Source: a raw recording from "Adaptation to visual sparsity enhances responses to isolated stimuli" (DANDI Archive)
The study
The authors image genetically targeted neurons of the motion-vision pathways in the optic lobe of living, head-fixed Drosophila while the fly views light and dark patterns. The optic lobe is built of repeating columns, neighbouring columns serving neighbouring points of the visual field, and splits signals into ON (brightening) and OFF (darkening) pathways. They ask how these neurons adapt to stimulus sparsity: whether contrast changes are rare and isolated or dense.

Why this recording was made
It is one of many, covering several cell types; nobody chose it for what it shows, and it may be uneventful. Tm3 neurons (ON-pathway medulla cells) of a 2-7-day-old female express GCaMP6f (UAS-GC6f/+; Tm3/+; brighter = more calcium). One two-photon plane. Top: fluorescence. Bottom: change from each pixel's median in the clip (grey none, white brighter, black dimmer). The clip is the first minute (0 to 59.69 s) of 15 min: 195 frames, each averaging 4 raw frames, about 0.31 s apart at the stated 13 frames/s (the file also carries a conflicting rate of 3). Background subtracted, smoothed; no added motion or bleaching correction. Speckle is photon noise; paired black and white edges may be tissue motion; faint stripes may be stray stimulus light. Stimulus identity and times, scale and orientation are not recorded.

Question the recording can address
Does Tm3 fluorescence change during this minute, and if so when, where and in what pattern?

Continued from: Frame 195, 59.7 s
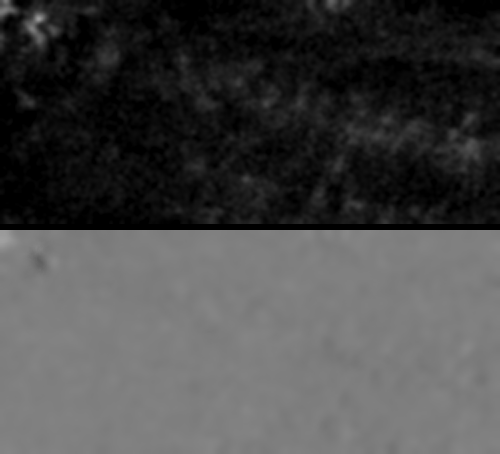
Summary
Tm3 neurons carry brightening signals through the medulla. From other work, L1 signals reach Tm3 with inverted sign, so Tm3 calcium rises to light (PMC6845231), and Tm3 cells probably give cholinergic input to T4 (PMC5413067). GCaMP6f reports calcium more slowly than the voltage changes.

Here a band of Tm3 processes, probably neighbouring columns in one layer, starts well above its median for the minute. Within 0.3 s the whole band brightens further, to about three to six times its median, and deeper puncta peak shortly after. Signals then fall, with local flares (far end at 1.8 s) and a broad rise at 3.7 s. The far half reaches its median by about 8.6 s, the half nearer the bright neurite only near 13.5 s. Fibres outside the band stay nearly constant after about 1 s, so bleaching is unlikely to explain most of this decline.

From 12.6 s much of the band responds about every 6 s: 12.6, 19.4, 25.2, 31.4, 37.2, 43.7, 49.8 and 55.7 s. The strongest responses, at 19.4, 31.4, 43.7 and 55.7 s, start at the bright neurite and reach the far half within roughly 0.6-1.2 s. The others start nearer the middle and end at the neurite, weakly so at 37.2 s. The far half also flares outside this rhythm, notably at 23.4, 27.4, 28.6 and 53.5 s.

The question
Tm3 fluorescence clearly changes, in a pattern. It is highest in the first second, declines over about 13 s, and then shows brief rises about 6.1 s apart in the half nearer the neurite and in the middle, to roughly 1.4-2.2 times the median. Successive rises cross the columns in alternating directions. The repeat is about 12 s for each direction, if the stated frame rate is right.

Mi1 cells of another fly in this dataset respond at nearly the same times and also reverse their order on each pass. Measured tissue shifts do not follow these rises, and fibres outside the band change by only about 10%. The regular rises are therefore most likely visual ON responses to a pattern moving back and forth, although the stimulus record itself is missing. The far half and far end show no reliable tie to this rhythm. A single minute without stimulus identity cannot show adaptation to sparsity; the four strongest responses show no steady decline.

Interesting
1. Tm3 columns brighten in sequence, with the direction alternating on all eight passes from 12.6 to 55.7 s. Neighbouring columns view neighbouring points, so this probably traces an ON edge or bar moving to and fro. Confidence is moderate to high for the order and moderate for the cause; the 37.2 s pass is weak. Aligning the recording with the stimulus log would test it.

2. Deeper puncta brighten with the stretch of band directly above them, not with distant stretches. At 43.7 s the punctum below the middle rises, and at 44.6 s those below the far half, following the sweep. They are probably arbors of the same Tm3 columns in another layer. Confidence is moderate to high, although a few puncta brighten alone (58.2 s). Sparse labelling with fast volumetric imaging could trace the cells.

3. The far half flares at 27.4 and 28.6 s while the rest of the band stays level, and Mi1 cells of the other fly show no matching rise. Those columns may view a local stimulus feature, or be active without one. Confidence in the event is high, in its cause low. Repeating the same stimulus, and recording in darkness, would separate these.

